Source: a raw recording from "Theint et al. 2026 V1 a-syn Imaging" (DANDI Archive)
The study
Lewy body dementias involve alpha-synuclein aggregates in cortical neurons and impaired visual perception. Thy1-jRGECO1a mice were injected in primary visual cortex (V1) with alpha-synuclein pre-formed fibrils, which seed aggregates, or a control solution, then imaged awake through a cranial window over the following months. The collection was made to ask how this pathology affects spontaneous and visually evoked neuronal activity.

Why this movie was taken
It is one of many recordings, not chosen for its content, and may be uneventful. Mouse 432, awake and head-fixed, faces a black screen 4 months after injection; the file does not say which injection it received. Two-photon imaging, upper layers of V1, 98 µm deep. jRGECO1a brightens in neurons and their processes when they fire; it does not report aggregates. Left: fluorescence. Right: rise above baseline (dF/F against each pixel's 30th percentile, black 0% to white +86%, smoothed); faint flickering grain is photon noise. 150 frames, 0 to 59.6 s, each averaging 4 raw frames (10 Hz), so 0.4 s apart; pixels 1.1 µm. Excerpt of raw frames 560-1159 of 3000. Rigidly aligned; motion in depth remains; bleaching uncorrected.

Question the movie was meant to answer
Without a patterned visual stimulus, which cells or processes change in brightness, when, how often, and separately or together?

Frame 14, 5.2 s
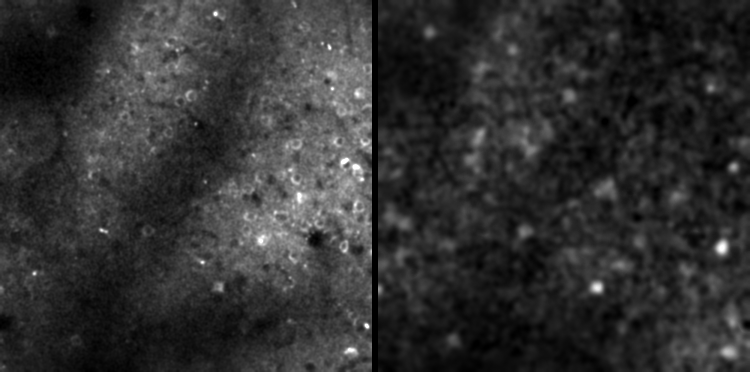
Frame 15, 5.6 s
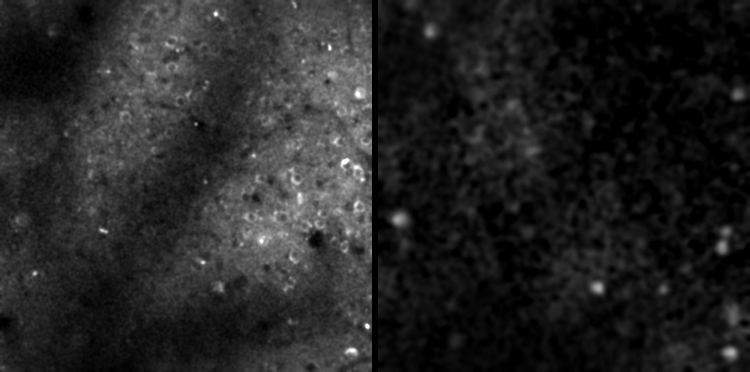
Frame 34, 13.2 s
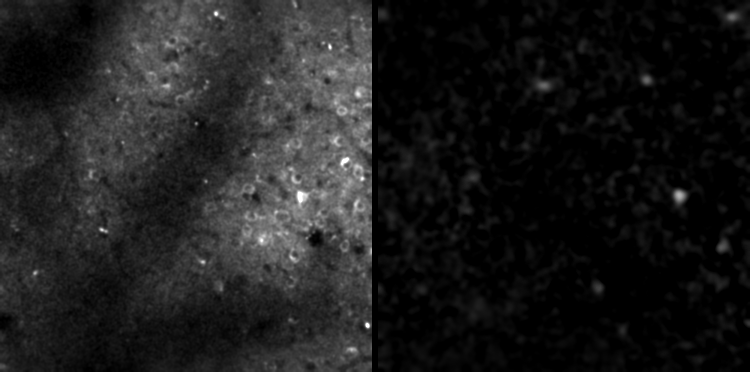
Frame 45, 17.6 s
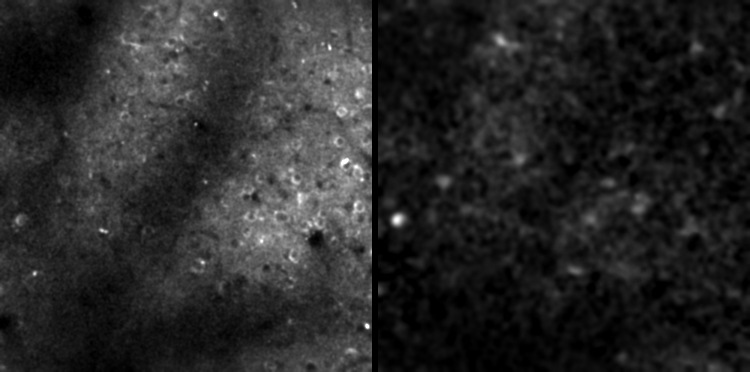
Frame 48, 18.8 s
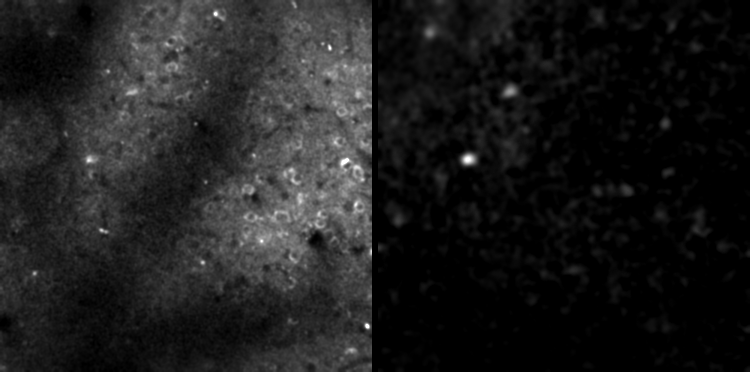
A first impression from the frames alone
One neuropil zone in the sparse patch brightens repeatedly and sometimes outlasts the field-wide rise. Seen: a diffuse, multi-cell-wide glow returns at about the same place at 5.2-5.6, 17.6-18.4, 25.2, 32.0, 40.8 and 46.8 s, and faintly at 54.4 s. At 5.6 s it remains while the dense-patch side has fallen, and at 40.8 s it rises with little neuropil change elsewhere. No bright soma sits at its centre. The notes treated 40.8 and 48.0 s as separate local rises; recurrence at one site was not described. Known: neuropil signal pools dendrites and axons, and this indicator clears within a frame, so persistence implies continued local input. Inference: a long-range axon field, the apical tufts of a few deeper cells, or an out-of-focus active cell. Depth movement or blood-volume change beside the vessel shadows could also favour this zone.

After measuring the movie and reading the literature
One cortical patch often brightens more than its surroundings
In one minute of one awake mouse's recording, a hand-picked patch of visual cortex roughly 80-100 micrometres wide clearly outshone its surroundings at 10 of 15 moments when the whole view brightened and once lit up largely alone, but it did not stay lit longer than the rest.

Two parts of the original reading come out against it. The zone does not outlast the field: after 15 field peaks it kept 0.57 of its rise against 0.55 for the field. It is not a site of many independent events: one strong isolated event occurred, and 9.6% of sites have such an event.

What remains is a repeated local difference. With the display gamma inverted on the fluorescence panel and somata masked, the zone exceeded its surround at 15 of 15 field peaks, by more than 0.02 dF/F at 10. It held the sparse patch's dF/F maximum at only 6 of 15. The residual is not photon noise (split-pixel r 0.90).

Most of the glow is shared. The field explains 78% of the zone's variance; the zone follows it with gain 1.55 and 1.44 in the two halves, and 1.40 after motion and sharpness regression. Correcting for gain removes most of the excess at 5.2, 5.6, 17.6 and 54.4 s. From 40.0 to 41.2 s, however, the zone reaches 0.153 while the field stays near 0.03, with a half-radius of about 40-50 um.

The cause of the gain is untested. Low static background inflates dF/F in the sparse patch, and in absolute brightness the dense patch responds similarly; but within the sparse patch gain does not peak where baseline does. A baseline offset error could change its size, moving the site between the top 0.3% and 3.1%. Dense active processes are the simplest inference. Nearby somata do not track the residual and fine texture barely repeats (0.044 against 0.010), which weakens a single-arbor account.

Depth motion and blood volume stay open. Motion and sharpness absorb a third of the residual, and the isolated event falls in a run of slightly shifted frames. Against this, other frames with that shift show no rise, and an unsaturated static spot does not follow the field (slope 0.10 +- 0.18).

None of five other movies has so large a local gain excess (0.11-0.16 against 0.36), but this field is more uneven generally, and weaker fixed differences occur in all five. The site was chosen by eye in one 60 s excerpt and could not be retested.

The nearest paper opened, PMC5519560, shows coherent V1 neuropil with slow spatial decay. Layer 1 patches are known anatomically. What may be new is only this spot's size of gain during spontaneous activity. The preprint itself could not be opened. Injection status is unknown, so nothing here concerns synuclein.

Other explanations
1. Independent local axonal input (about 0.15). For: diffuse 40.0-41.2 s event, four frames, no bright soma at its centre; residual autocorrelation is longer than the field's (0.64 and 0.42 against 0.48 and 0.06 at lags 1 and 2). Against: one isolated event only, a kind found at 9.6% of sites; 78% of variance shared with the field.
2. Apical tufts of a few deeper cells, or an out-of-focus cell (about 0.1). For: filament-like texture at 40.8 s; some event pairs share fine structure (r up to 0.37). Against: mean fine-pattern correlation 0.044 against 0.010 in controls; somata within 60 px do not track the residual (mean r 0.002, 19 peaks; best 0.23). Needed test, imaging just above and below, cannot be run.
3. Depth motion or blood volume (about 0.15). For: motion plus sharpness regressors give R2 0.33 on the residual and 0.58 on the raw trace; local vertical shift correlates 0.30 with the residual; the 40.4-41.2 s frames have a sustained 0.25-0.3 px shift; the zone lies between vessel shadows; fine structure at the 12 top-residual frames scales like the envelope (0.129 against 0.137), as multiplicative dimming would. Against: other frames with that shift show no rise (mean -0.014); gain survives regression at 1.40; the unsaturated spot at (103,230) has slope 0.10 +- 0.18 where 1 is expected (other unsaturated spots 0.21 +- 0.26 and -0.45 +- 0.24); at 40.4-40.8 s fine structure scales less (0.080, CI 0.028-0.147, against 0.158). No static reference channel or vessel-width trace, so not excluded.

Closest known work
Nearest: PMC5519560 (passages opened). Neuropil in mouse V1 is highly correlated (about 0.67 awake), falling about 11% over 200 um. Same: dominant shared signal with slow spatial decay (raw r 0.93 near, about 0.7 by 180-220 um). It also mentions small spatial inhomogeneity. What is left: one spot's recurrent gain of about 1.5 during spontaneous activity, which I did not see in those passages.
PMC11033472 (passages opened): anatomical M2+ patches and interpatches in V1 layer 1, with clustered axons and apical dendrites. Same: lateral modularity. Differs: fixed tissue, no activity.
PMC12119086 (passages opened): spatially heterogeneous haemodynamic occlusion in two-photon data; a rival mechanism.
PMC6181368 (passages opened): Thy1-jRGECO1a half-decay 110-180 ms.
PMC8632658 (passages opened): only the abstract and introduction appeared; spontaneous and evoked barrel-cortex activity, no match.

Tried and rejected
Rejected: greater persistence than the field (0.57 against 0.55); eight or nine independent zone events (one isolated); lateral shift as the whole cause; a single reproducible arbor. Not counted as significant: 10 local-event onsets at the zone (top 1.3% of sites), because the site was preselected, my estimate is only about 35 independent patches in the field, and the best sites of other movies reach 7-19. 
Not runnable: all 3000 raw frames, static reference channel, adjacent depths, injection status; vessel width was not measured. Failures: dense-box trace returned NaN; first motion script crashed, both replaced.
Processing: averaging four frames hides sub-0.4 s timing; smoothing and dim-pixel damping shape the right panel, so I measured the left panel, whose zero clipping is 0.5% and saturation 0.05%. These cannot create a gain hump that holds in both halves; a wrong dark offset could change its size. Choosing a 60 s excerpt and one site by eye can exaggerate it.

